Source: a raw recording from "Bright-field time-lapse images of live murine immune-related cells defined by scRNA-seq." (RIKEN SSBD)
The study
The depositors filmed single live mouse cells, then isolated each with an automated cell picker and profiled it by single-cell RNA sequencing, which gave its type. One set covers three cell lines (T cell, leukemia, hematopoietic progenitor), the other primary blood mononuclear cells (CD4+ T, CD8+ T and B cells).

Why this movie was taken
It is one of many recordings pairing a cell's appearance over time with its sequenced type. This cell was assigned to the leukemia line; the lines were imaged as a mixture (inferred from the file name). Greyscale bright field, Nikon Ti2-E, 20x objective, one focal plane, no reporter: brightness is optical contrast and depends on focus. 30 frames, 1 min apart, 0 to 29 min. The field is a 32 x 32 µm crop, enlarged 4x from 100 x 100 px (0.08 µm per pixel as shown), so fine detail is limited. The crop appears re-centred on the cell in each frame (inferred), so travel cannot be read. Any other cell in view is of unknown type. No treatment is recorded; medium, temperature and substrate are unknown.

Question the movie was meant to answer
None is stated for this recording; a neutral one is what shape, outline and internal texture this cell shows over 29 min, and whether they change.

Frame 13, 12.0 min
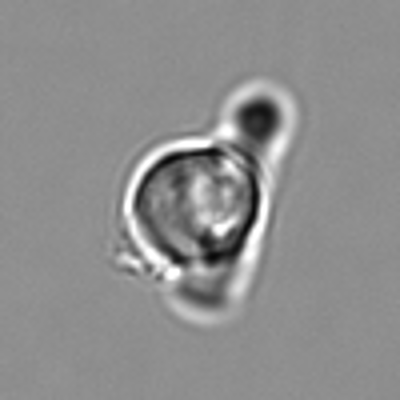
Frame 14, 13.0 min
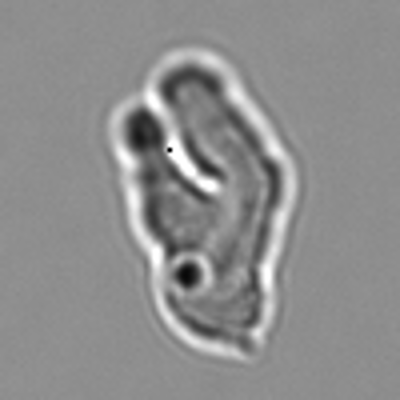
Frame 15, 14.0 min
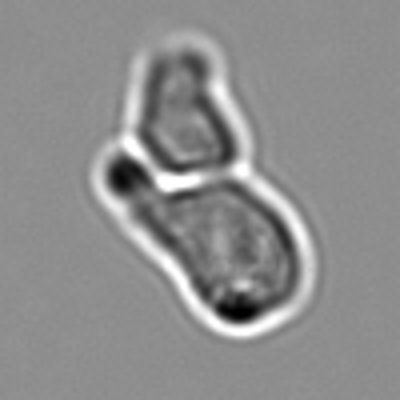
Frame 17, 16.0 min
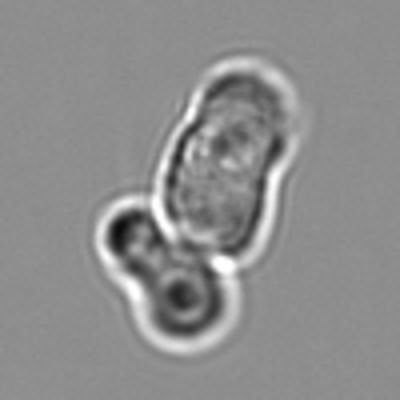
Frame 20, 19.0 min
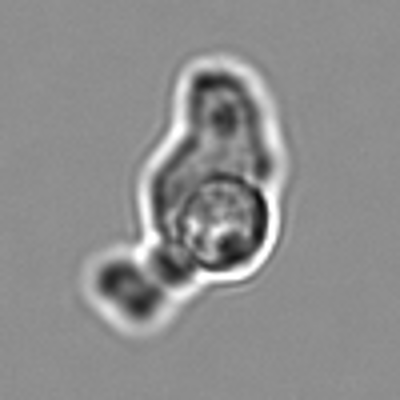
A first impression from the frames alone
One constriction may travel from front to rear along the whole cell, passing its contents through a narrow neck without any visible obstacle. The notes treat the 13-16 min axis reversal and the later rear lobe as separate steps. In sequence they could be one process. The cleft cuts in beside the arm at 13 min and nearly divides the cell at 14-15 min, with the smaller part in front. At 16 min the front part is the larger. By 17-18 min only a small rear lobe is left behind the constriction, and at 19-20 min only tail, bead and a small lobe. The front's share thus mostly grows while the rear's shrinks. Constriction rings through which the body squeezes are known in other moving lymphoid cells. A ring fixed to the substrate or cortex while the cell flows through it would look like this, but no confining object is seen here. If it is real, the cell can generate its own pore, and the nucleus probably has to cross it. Alternatives are a narrow adhesion gripping one point, or several unrelated pinches sampled once a minute.

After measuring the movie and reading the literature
Cell shifts its bulk past a pinched waist
In one event in one crawling mouse leukemia cell, the cell pinches nearly in two beside its tail and within about six minutes most of its visible area lies on the new front side, but one picture a minute cannot show that a single travelling ring did this.

The decisive tests, filming every few seconds in 3D with actin, myosin and DNA labels, cannot be run on these data. Mechanism and nuclear passage are therefore untested, and what follows is one event in one cell.

This leukemia cell crawls with a dark bead-tipped tail. At 13 min a new arm lies beside the tail, at 14-15 min a waist nearly divides the cell, and by 16-20 min most of the visible area is on the new front's side, with a small lobe left at the tail.

With hand-placed cuts the front share rises in 6 of 7 steps, from 0.34 to 0.80, and falls to 0.72 at 20 min. It is a step: rear area halves, from 151 to 75 µm², between 15 and 16 min. Cut position and outline tightness change shares by a few hundredths where the parts separate. The waist itself is less secure. Outline measurements detect it in only 2 of 8 frames, and at 18 min there is no outline dip. A dark granule in the rear lobe at 14-16 min is ahead of the waist at 18 min, if it is the same granule.

The faint background pattern let the re-centred crop be placed in a common frame. Between 15 and 16 min the waist position shifts about 6 µm, mostly rearward, while the rear pole moves 0.4 µm; the waist then travels more than 20 µm with the cell. A fixed adhesion point is therefore unlikely, provided the pattern marks the dish. Relative to the tail bead the waist stays at 4.6-7.9 µm in 6 of 6 measured frames, so it does not run the cell's length.

One of five other movies, the only other crawling leukemia cell, is similar in part: its rear lobe goes from 66 to 37, 31 and 23 µm², with the front clipped by the crop. Its waist nearly disappears in the frame between. The four cells without it were not crawling.

Projection could bias this: rounding lowers projected area (171 µm² at 17 min), and areas are not volumes. It is unlikely to produce the whole change, since total area at 20 min (230 µm²) is near that at 15 min (243) while the share has gone from 0.38 to 0.72. Averaging played no part; sparse sampling could well make separate pinches look like one.

The best reading is amoeboid repolarisation past a narrowing near the tail base; one persistent travelling ring is about 0.15. The record reports nothing on it. Belt-like constriction in stable-bleb cells (PMC4328143) is the nearest known result opened.

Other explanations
1) One self-made ring moving rearward over the cell (first reader), about 0.15. For: rear pole nearly still while the waist shifts toward it at 15-16 min. Against: stepwise, reverses in frame 21, no outline dip in frame 19, waist stays near the tail, replicate waist nearly lost. Needed test, not runnable here: seconds-scale 3D filming with actin, myosin and DNA labels.
2) Unrelated pinches that open and re-form, about 0.15 as a full account. For: frame 19, plate9_69 frame 22, 1-min sampling. Against: the pinches keep the same place by the tail base. The best explanation does not exclude reopening.
3) Adhesion gripping one substrate point: disfavoured, under 0.05. The waist moves more than 20 µm net in background coordinates. This assumes the pattern is fixed and the stage repeatable; the only control, a debris particle in plate9_69 frames 29-30, agreed to only about 0.9 µm. A loose tether is possible.
4) Two cells at 14-15 min, under 0.05. Outline area is 239-243 µm² in frames 14-16 and 230 in frame 21, with one body before and after. A true contact of two cells in plate7_28 gives a deep waist ratio of 0.40-0.46 and separate outlines. Against this dismissal: no membrane dye, and a bright band crosses most of the waist in frame 15.
5) Projection and focus: see full report; can change shares, unlikely to make the whole change.

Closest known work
Nearest: PMC4328143 (opened, one passage). Stable-bleb zebrafish progenitors are shaped by anisotropic cortical tension acting as a belt-like constriction across the polarity axis. Same: a narrowing attributed to the cell itself. Differs: stable pear shape, other species and cell type, mechanism tested there and not here. Left as new: only the description of one leukemia cell whose area moves across a waist during polarity reversal.
PMC8253594 (opened, passages): myosin-enriched necks of leader blebs in confined melanoma cells. Differs: confinement, persistent neck.
PMC3305346 (opened, passages): front-to-rear curvature waves (~35 µm/min, non-adherent, absent without myosin II) in Dictyostelium. Differs: bumps along the sides; too fast for 1-min sampling.
PMC9337749 (opened, passages): bleb review; no matching waist in the passages read.
PMC4749172 and PMC9473612: opened at search terms; no matching event found.
Classical lymphocyte constriction rings are recalled only; searches found no open paper, so this absence does not show novelty.

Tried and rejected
Automatic waist detection: the loose outline found none in this movie and the tight one only frames 20-21; it did find the two-cell contact in plate7_28 and waists in plate9_69. Local width across the cut shows a clear dip only in frames 20-21. Thresholded inner-outline segmentation failed on most frames. The direct 13-to-14 background match was ambiguous (6.8 against 6.5) and was replaced by multi-lag pairs. Notches in frame 19 and the cut in frame 14 are the least certain. The black dot in frame 14 is a single-frame speck; similar specks occur once in two other movies.

